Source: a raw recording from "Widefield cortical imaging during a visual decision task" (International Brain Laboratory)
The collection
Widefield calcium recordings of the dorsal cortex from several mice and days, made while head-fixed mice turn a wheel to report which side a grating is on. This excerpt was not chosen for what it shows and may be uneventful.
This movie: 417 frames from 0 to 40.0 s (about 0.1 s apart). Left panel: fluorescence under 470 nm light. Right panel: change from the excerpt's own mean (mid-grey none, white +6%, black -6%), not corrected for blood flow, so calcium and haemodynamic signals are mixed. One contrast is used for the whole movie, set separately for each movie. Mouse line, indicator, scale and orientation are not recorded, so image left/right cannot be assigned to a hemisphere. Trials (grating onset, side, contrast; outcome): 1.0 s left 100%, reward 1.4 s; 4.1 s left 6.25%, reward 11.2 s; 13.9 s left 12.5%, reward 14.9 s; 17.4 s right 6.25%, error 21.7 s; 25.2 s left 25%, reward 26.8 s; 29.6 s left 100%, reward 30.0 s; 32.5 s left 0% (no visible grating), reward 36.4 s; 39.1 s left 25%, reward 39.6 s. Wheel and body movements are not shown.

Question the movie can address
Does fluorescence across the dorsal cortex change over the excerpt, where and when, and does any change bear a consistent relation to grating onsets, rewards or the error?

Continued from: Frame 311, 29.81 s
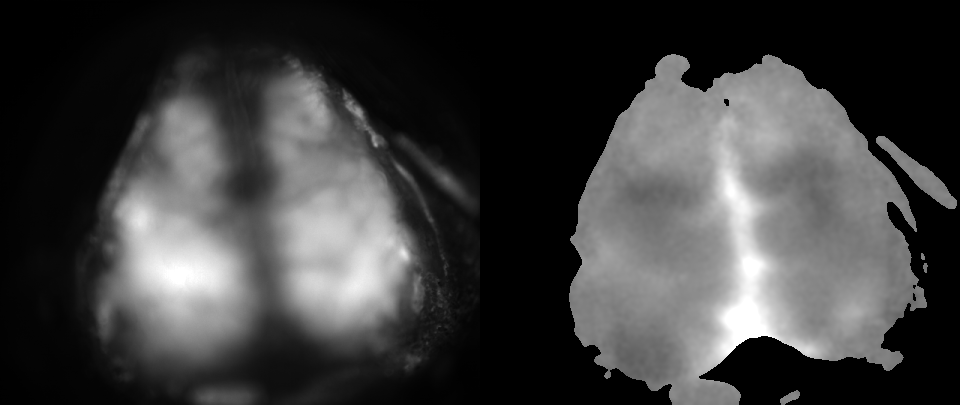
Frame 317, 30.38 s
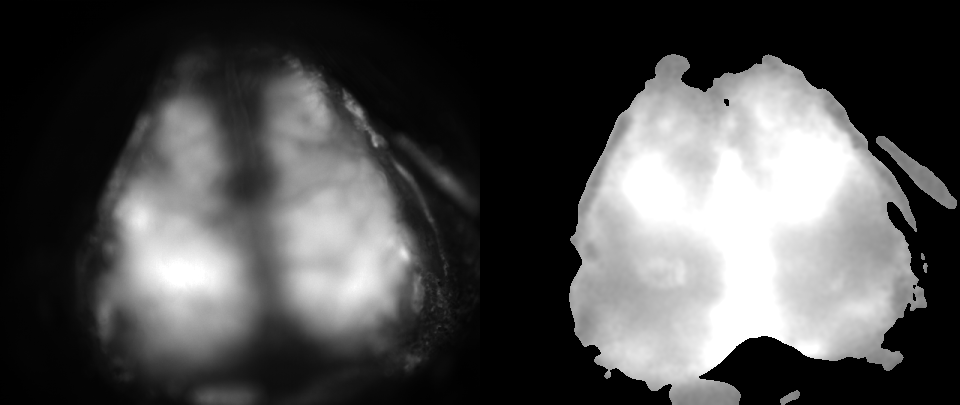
The mouse's frontal cortex activates during the answer, and sensorimotor cortex then follows around and after reward (30.0 s). Frontal cortex lifts on both sides by 29.90 s, before reward. Matching patches, probably limb motor and somatosensory cortex, emerge from 30.10 s where the pre-answer deficits lay, and strengthen by 30.29 s even as the sinus surge narrows. That separation favours calcium entry, probably with continued turning, licking or postural movement, and extends the post-outcome pattern to this trial.

The posterolateral patch stays about 1–2% above the matching area of the other hemisphere through 30.19 s; the gap narrows as both rise. A brief, one-sided lead of this kind strengthens the case for a visual response to the full-contrast grating.

At 30.38 s nearly the whole cortex rises by a further 1.5–3% within one frame, and the sinus and both patches exceed the display limit. Neuronal firing may contribute, especially in the patches, but so broad a step probably includes brain movement or a sudden shift of blood, so its full height cannot be read as calcium. A change in illumination is unlikely, because fluorescing material just outside the cortex rises only about 0.3%.

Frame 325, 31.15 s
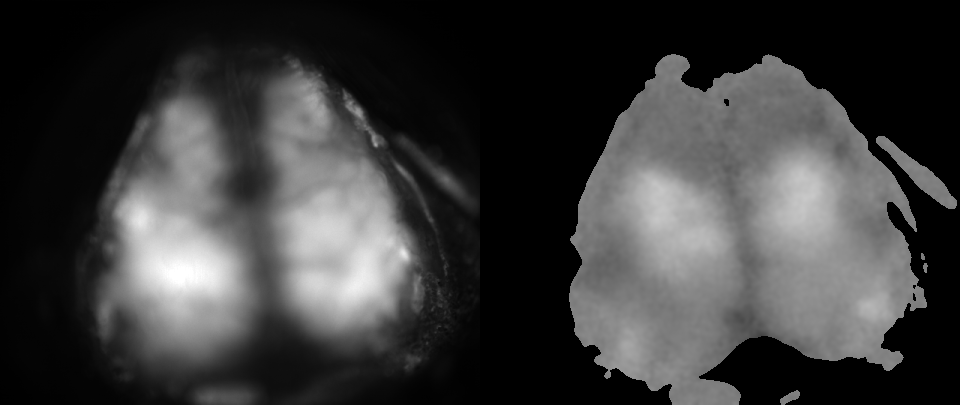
The mouse's sensorimotor cortex stays active on both sides for over a second after reward, while the cortex-wide jump collapses. About three quarters of that jump is lost by 30.48 s, too quickly for calcium decay or blood inflow to explain it all, which supports brain movement or a sudden shift of blood. The paired patches outlast it, remaining clear at 31.06 s and, slightly weaker, at 31.15 s, when the sinus is dark and frontal cortex has dimmed. They therefore most likely report neuronal calcium, perhaps with licking or limb movement. In one hemisphere, activity extends from an anterolateral focus medially and posteriorly between 30.67 and 30.87 s, a spread also seen after the error, so it is not specific to reward.

Posterolateral foci, probably visual, now stand out in both hemispheres, one more distinctly. This is a later, shared rise that follows the one-sided lead at grating onset. The standard task holds a correctly centred grating for about a second (PMC8137147), which could engage both visual areas, but arousal could too.

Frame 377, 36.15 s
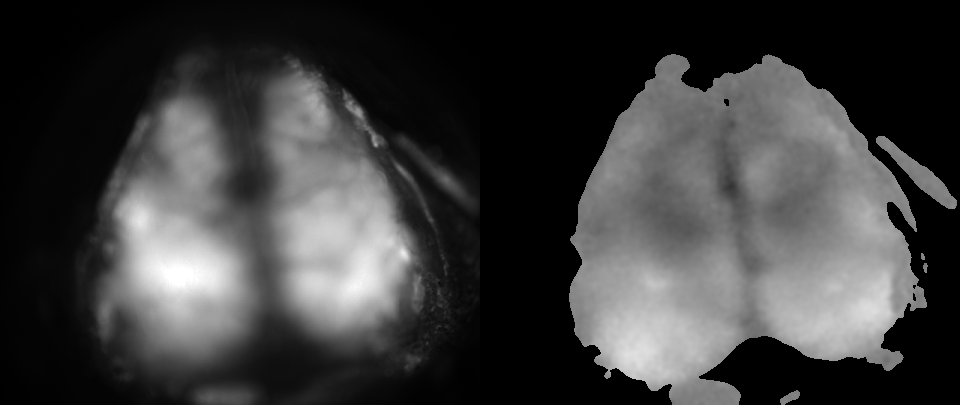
The mouse's posterior cortex, probably visual and neighbouring retrosplenial areas, brightens strongly in both hemispheres without any visible grating. Posterolateral areas begin to stand out by 34.52 s, about two seconds into the 0% contrast trial. By 36.15 s the rise is broad, about 4% a quarter of a second before reward, while the sinus stays near or below its mean, so calcium entry is likely. No visual pattern can have caused it, so similar bilateral rises at 9.71 and 20.77 s, late in other waits, need not be grating responses either. Rising arousal, expectation or eye movements are possible sources; falling blood volume could add.

After the previous reward, sensorimotor activation has reversed by 32.02 s into deeper, unequal deficits slightly more anterolaterally, repeating the earlier sequence; delayed blood inflow and reduced firing could both contribute. This largely fades by 33.1 s, but paired deficits return by 34.52 s with at most a slight rise before them. Delayed inflow explains that second dip poorly; quieter sensorimotor neurons while the mouse waits fit better.

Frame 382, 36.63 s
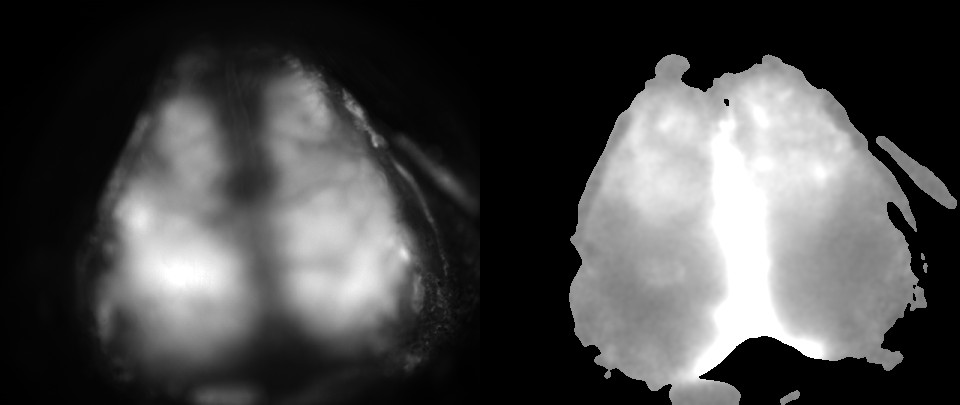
As the mouse answers without any visible grating, activity shifts from posterior to frontal cortex. The posterolateral, probably visual, brightness begins to weaken at 36.35 s, is down by about a third at 36.44 s and falls from about 4% to 1% by 36.63 s, while frontal and probably anterior motor cortex rise to nearly 5% on both sides. Light added everywhere would lift both regions, so their opposite changes point to frontal calcium entry, probably with wheel turning and then licking, and to reduced posterior firing. Blood inflow alone is too slow for the posterior loss. Medial cortex beside the sinus does not share the loss. Posterior brightness also faded around the 11.2 and 26.8 s rewards, so movement or an arousal change may quieten this area. Brain shift may still enlarge the frontal rise, where small bright specks appear.

The sinus reverses by 36.35 s, just before reward (36.4 s), then passes +6%; reward cannot start the surge. The sensorimotor deficits are gone: these areas, about 1% below their mean at 36.25 s, stand almost 4% above it by 36.63 s, and over 4.5% anterolaterally. They are not yet distinct from the frontal lift.

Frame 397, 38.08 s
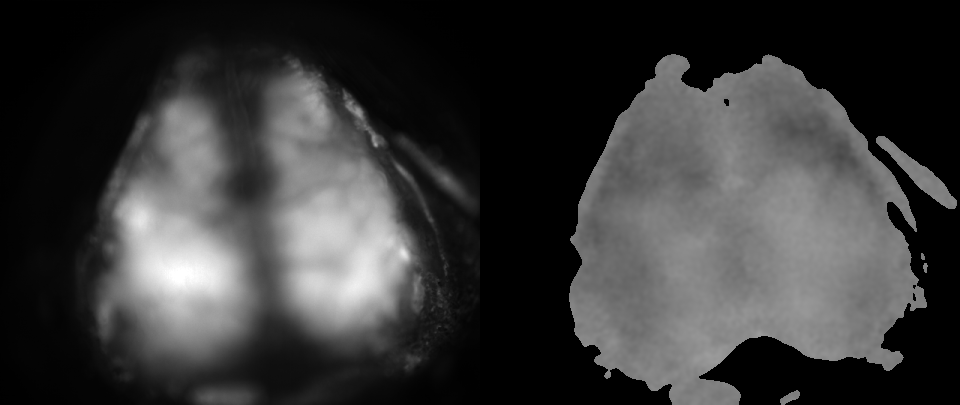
After the reward (36.4 s), the mouse's sensorimotor cortex stays active on both sides as the frontal lift fades. A compact anterolateral focus stands out in one hemisphere at 36.92 s. By 37.12 s the sinus surge is gone and frontal cortex is back near +1%, yet both patches remain about 3–4% above their mean. The sinus pulses again at 37.21 and 37.40–37.50 s, and the patches are clear once more at 37.60 s without it. Calcium entry is therefore their likely source, perhaps with licking or limb movement, which would also explain the repeated pulses. All seven outcomes so far have been followed by such activity, now without any visible grating, so visual input is not needed.

The patches weaken by 37.88 s and are nearly lost by 38.08 s, as anterolateral deficits appear, deeper in the hemisphere with the compact focus. These overlap cortex that brightened over a second earlier, so delayed blood inflow fits, though quieter neurons may contribute.

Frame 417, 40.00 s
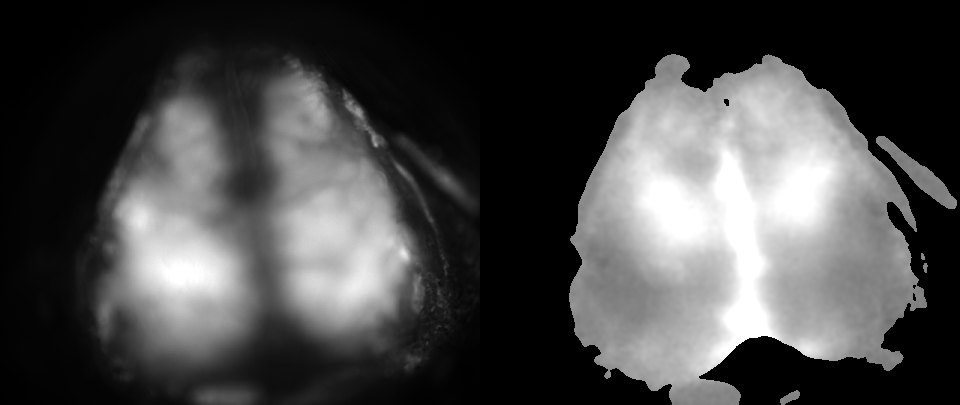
The mouse's sensorimotor cortex activates strongly in both hemispheres within 0.4 s of the last reward (39.6 s), so all eight outcomes, including the error, are followed by such activity. The sinus has passed +6% by 39.52 s, just before the reward, as frontal cortex rises to about 2%. The two central patches rise with it only mildly, then climb steeply between 39.81 and 39.90 s and pass the display limit by 40.00 s. That lag behind the frontal lift, with lateral posterior cortex staying near its mean, points to calcium entry, probably with limb movement or licking. In a similar wheel task, movement-related activity covers the dorsal cortex but is strongest in primary motor and somatosensory areas (PMC8324299).

Beforehand, the anterolateral deficits deepen at 38.37 s and then give way to central ones by 39.04–39.33 s. Cortex active around 37.6 s thus darkens over a second later, which fits delayed inflow, with quieter neurons before the grating (39.1 s) possibly adding to it.

At 39.33 s, about 0.2 s after onset, no clear one-sided visual response to this 25% grating appears. Across this excerpt, one-sided visual activation follows only the two full-contrast gratings, while frontal and sensorimotor activity accompanies every answer and outcome, probably through movement.

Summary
The dorsal cortex of this mouse alternates between two broad states. While the mouse waits, paired sensorimotor areas often sit below their mean (0.00, 17.12, 39.04–39.33 s), while visual and retrosplenial cortex drifts, usually in both hemispheres: dark near 13.65 s, bright at 5.8 and 36.15 s. Around answers, frontal cortex often brightens first. Central patches, probably limb motor and somatosensory cortex, then activate in both hemispheres, usually within a second, and can last over a second. This follows all seven rewards (above 4% each time) and, less strongly and more briefly, the error (21.92–22.31 s). Neuronal calcium entry during wheel turning, licking or posture change is the likely source. These areas often then dim (23.08, 28.65, 38.08 s), through delayed blood inflow, quieter neurons or both. The venous sinus surges quickly around each answer, but also without one (19.81 s). At 30.38 s almost the whole cortex jumps, too abruptly and briefly to be calcium alone.

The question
Partly answered. Fluorescence clearly changes, and the most consistent relation is bilateral sensorimotor activation after every outcome, seen at 1.92–2.69, 11.73–12.98, 15.29–16.44, 21.92–22.31, 26.92–27.88, 30.10–31.15, 36.54–37.79 and 39.81–40.00 s. It follows the single error too, so it is not specific to reward, though it was weakest there; in two other sessions of this mouse errors also usually gave less than rewards. Without movement records, turning, licking and outcome cannot be separated. Full-contrast left gratings have a likely visual effect: both are followed within 0.2–0.3 s by a one-sided posterolateral lead of nearly 2% (1.25, 29.81 s), in the same hemisphere. A rise of that size and direction occurs only once elsewhere in the excerpt. In other sessions of this mouse, two more full-contrast left gratings shift the balance the same way and two of four right ones clearly the opposite way. Fainter gratings show no clear effect. Eight trials and uncorrected blood signals leave weak visual responses and error-specific activity unresolved.

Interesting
First, posterior cortex rises and falls in both hemispheres without a matching visual event: it brightens before the answer on the 0% trial (36.15 s) and dips briefly before onset at 28.85–29.52 s. Arousal or eye movement could drive this. I am fairly confident it is not grating-driven, less so of its cause; compare it with pupil and eye tracking.

Second, sensorimotor deficits often follow activation by about a second, over anterolateral as well as central cortex, but their depth does not track it: after the error the weaker side darkened more (23.08 s). Inflow and reduced firing may combine; confidence is moderate. Blood-volume correction with violet excitation or green reflectance, plus electrical recording, would separate them.

Third, the sinus surges around all eight answers, at 25.77 s a second before the outcome and at 19.81 s without one. It repeats in pulses for a second or so after most rewards, but not after the error, as licking might produce. Equally dim lateral cortex and material outside the brain scarcely brighten, so extra light over the field is unlikely; movement shifting venous blood or the brain in depth is the better guess. Haemoglobin in veins draining to this sinus does fall early when mice run (PMC11931294), but confidence in the mechanism is low. Align wheel, lick and body video with violet-excited frames.

